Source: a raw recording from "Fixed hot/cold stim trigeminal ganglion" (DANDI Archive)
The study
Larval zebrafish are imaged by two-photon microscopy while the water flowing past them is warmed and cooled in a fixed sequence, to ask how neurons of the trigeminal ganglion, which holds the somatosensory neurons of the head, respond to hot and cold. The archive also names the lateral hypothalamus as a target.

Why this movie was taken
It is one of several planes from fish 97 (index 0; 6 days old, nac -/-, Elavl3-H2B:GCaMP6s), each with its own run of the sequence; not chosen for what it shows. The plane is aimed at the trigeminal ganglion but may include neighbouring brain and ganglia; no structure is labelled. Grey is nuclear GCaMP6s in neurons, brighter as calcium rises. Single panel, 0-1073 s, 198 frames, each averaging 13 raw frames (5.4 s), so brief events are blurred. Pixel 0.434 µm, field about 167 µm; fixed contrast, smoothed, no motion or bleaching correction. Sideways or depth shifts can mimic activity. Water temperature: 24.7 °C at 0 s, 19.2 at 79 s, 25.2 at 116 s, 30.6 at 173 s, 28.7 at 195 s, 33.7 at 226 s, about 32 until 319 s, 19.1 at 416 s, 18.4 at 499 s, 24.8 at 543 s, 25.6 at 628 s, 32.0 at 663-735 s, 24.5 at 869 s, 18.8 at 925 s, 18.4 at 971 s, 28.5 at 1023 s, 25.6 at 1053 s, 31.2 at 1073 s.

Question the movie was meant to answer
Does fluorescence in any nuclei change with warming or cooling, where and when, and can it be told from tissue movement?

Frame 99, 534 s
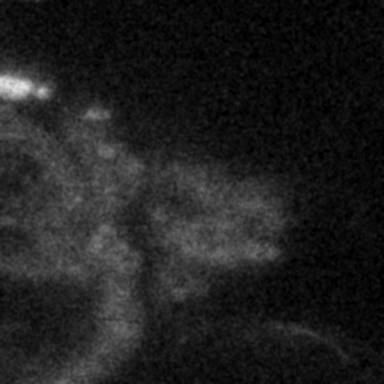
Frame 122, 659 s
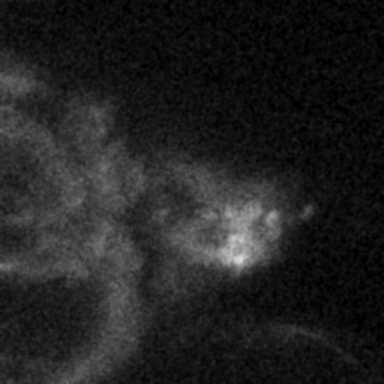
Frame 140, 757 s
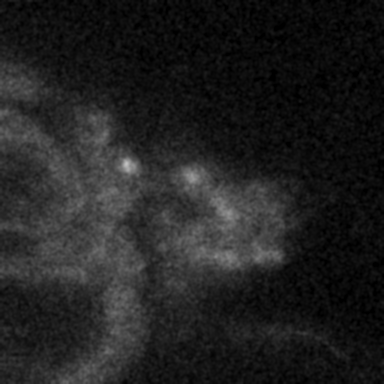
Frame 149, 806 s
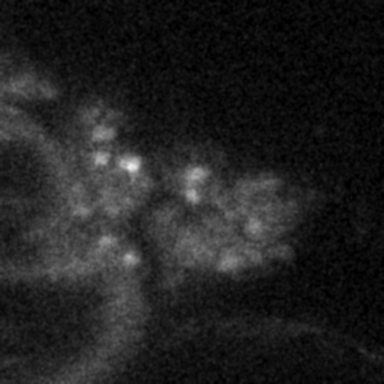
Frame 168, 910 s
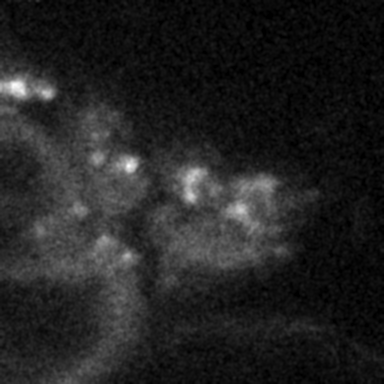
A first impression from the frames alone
The strip's level near 25 °C seems to depend on thermal history, in the opposite direction to slow calcium lag. Seen: near 25 °C approached from long cold (577-610 s), the strip is only slightly above background. Near 25 °C approached from heat (855 s), it is clearly brighter with distinct nuclei. At 0 s and 153 s it is intermediate. Slow calcium clearance would predict the reverse, with more signal after cold. Inference: the strip is not a pure thermometer. It may be depressed by long cold or report coolness relative to recent temperature. The notes describe it mainly as tracking level.

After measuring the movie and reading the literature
Cold-activated cells respond less after cold than heat
In one zebrafish larva, a cold-activated strip of nuclei was dimmer in 25 °C water after long cold than while cooling to 25 °C after heat, in 4 of 4 imaging planes; the cause, and whether it holds in other fish, is untested.

What cannot be settled comes first. The recording has no long hold at one temperature reached from both sides and no depth stack, and a focus check found that tissue texture differs between the compared periods in planes 0-2. The cause is therefore inferred.

The strip at the upper left is a group of nuclei that brighten four- to fivefold in cold water and return to a stable floor in warm water. The first reader saw it dimmer near 25 °C after cold than after heat, opposite to slow calcium clearance. Clearance is visible and comes first: the strip body is at 66% of its cold level at 539 s and 10% at 588 s. After that the reversed difference appears. The moments the reader compared were not at equal temperature. With recorded temperature matched, the body gap shrinks to 11% versus 20%, while the tip nucleus shows 2% versus 29%, using three or four frames after heat. The sign holds in 3 of 3 planes for the tip and 4 of 4 for the body, all in one larva. The body is not intermediate at 0 and 153 s as the reader said; it is brighter than at 855 s.

Each frame averages 5.4 s of one optical plane. Averaging cannot create a gap between periods lasting 50 s, but a single plane can lose cells through depth movement. Strip signal and focus index drift together during the long cold. Against depth as the whole cause, planes 0-2 all lose the strip together, and plane 3, where focus is steadier, still shows 5% versus 15%. Depth may contribute. A probe lag of 15 s would remove most of the body gap but not the tip's; the fast cooling ramp argues against such a lag.

A fixed temperature curve with lag fails for the tip in 3 of 3 planes. At similar temperature and cooling rate, the tip is lower soon after a short cold pulse than after heat in 3 of 3 planes, favouring history over direction alone. The body does not show this consistently, the plane-1 tip is high at the start without heat, and an adaptation term helps only 2 of 4 traces.

The strip is not unique: 88 of 113 cold-responsive peaks share the sign, but only 34 exceed control tissue and 5 oppose it. No strip was testable in two other fish.

The record says nothing on this. Relative coding of cooling is known in mouse cortex (PMC9946826), and silencing on warming in cold terminals (PMC4591370). What remains is a probable new example of a known principle.

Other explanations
1. Cooling direction or rate. For: the after-cold hold warms slowly while the after-heat stretch cools slowly; a rate term improves BIC for plane-1 tip (1060 to 946), main body (882 to 787), plane-2 tip (1028 to 1000), main tip little (928 to 919). Against: in main body and plane-2 tip the fitted rate sign is reversed (cooling lowers output); gap still mispredicted; tip test 3/3 against direction alone. The short post-cold cooling lasts only 4 frames. About 0.25 as main cause.
2. Depth or sideways shift. For: texture differs between windows (focus index 0.50 vs -0.59 main; 0.35 vs -0.44; 0.39 vs -0.22), and within the cold hold that index correlates with strip signal at -0.85, -0.98, -0.95 in planes 0-2, though both drift with time. Sharpness 0.096 vs 0.114. Against: quiet brain brightness differs 3% in the main movie; planes 0-2 all lose the strip rather than trading it; in plane 3 the index barely changes (0.09 vs -0.12) and the body gap is still 5 vs 15, though that plane is noisy. May contribute; as whole cause about 0.15.
3. Temperature mismatch or probe lag. For: advancing temperature 15 s cancels or reverses the body gap in planes 0, 1 and 3 (12/10, 8/7, 10/9), and 45 s cancels the tip gap. Against: tip gap persists at 15 s (1/22, 3/17, 0/13); the fast cooling ramp is dimmer at recorded 25.3 °C than the slow one in all tips and bodies (3-15), which implies net lag the other way. Tip 0.05; body 0.2.
4. Bleaching, clipping, run order: stable floor; start values 24, 34, 12 share no trend. About 0.03.
5. Slow calcium clearance: seen, but opposite in sign.

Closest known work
Nearest: PMC9946826 (opened at passages). Mouse cortex imaging: cool responses follow temperature change relative to adapted temperature, stated to match primary afferents and spinal neurons; includes transient and sustained cool cells. Same principle; differs in species, site and time scale (seconds).
PMC4591370 (opened at passages): mouse corneal cold terminals and model; firing rises on cooling and stops on warming, explained by TRPM8 desensitisation, with hysteresis. Same sign; silence lasts seconds, not a minute.
PMC4843090 (opened at passages): insect cold cells excited by cooling, inhibited by warming; no matched-level history test in passages read.
PMC10641456 (opened at passages): fly larva thermosensory sensitivity; nothing closer.
PMC7423123 (not opened): model of thresholds in cold neurons.
Left as new: only the example, a strip in one zebrafish larva on a time scale of about a minute. Zebrafish temperature-imaging papers remembered but not retrieved are leads only.

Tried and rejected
- Unmatched 577-610 s vs 855 s comparison: confounded by temperature; replaced by matching.
- Static-plus-lag model: rejected for tips 3/3. Rate vs adaptation: unsettled; some parameters sit on bounds.
- Direction alone: against for the tip 3/3, not for the body.
- Population-wide effect (88/113 by sign): cut to 34/113 after a control-tissue test.
- Depth as an excluded cause: withdrawn; the focus index differs between windows in planes 0-2.
- Cross-plane texture matching: too weak to measure depth.
- Fish 59 clump as homologue: not cold-responsive.

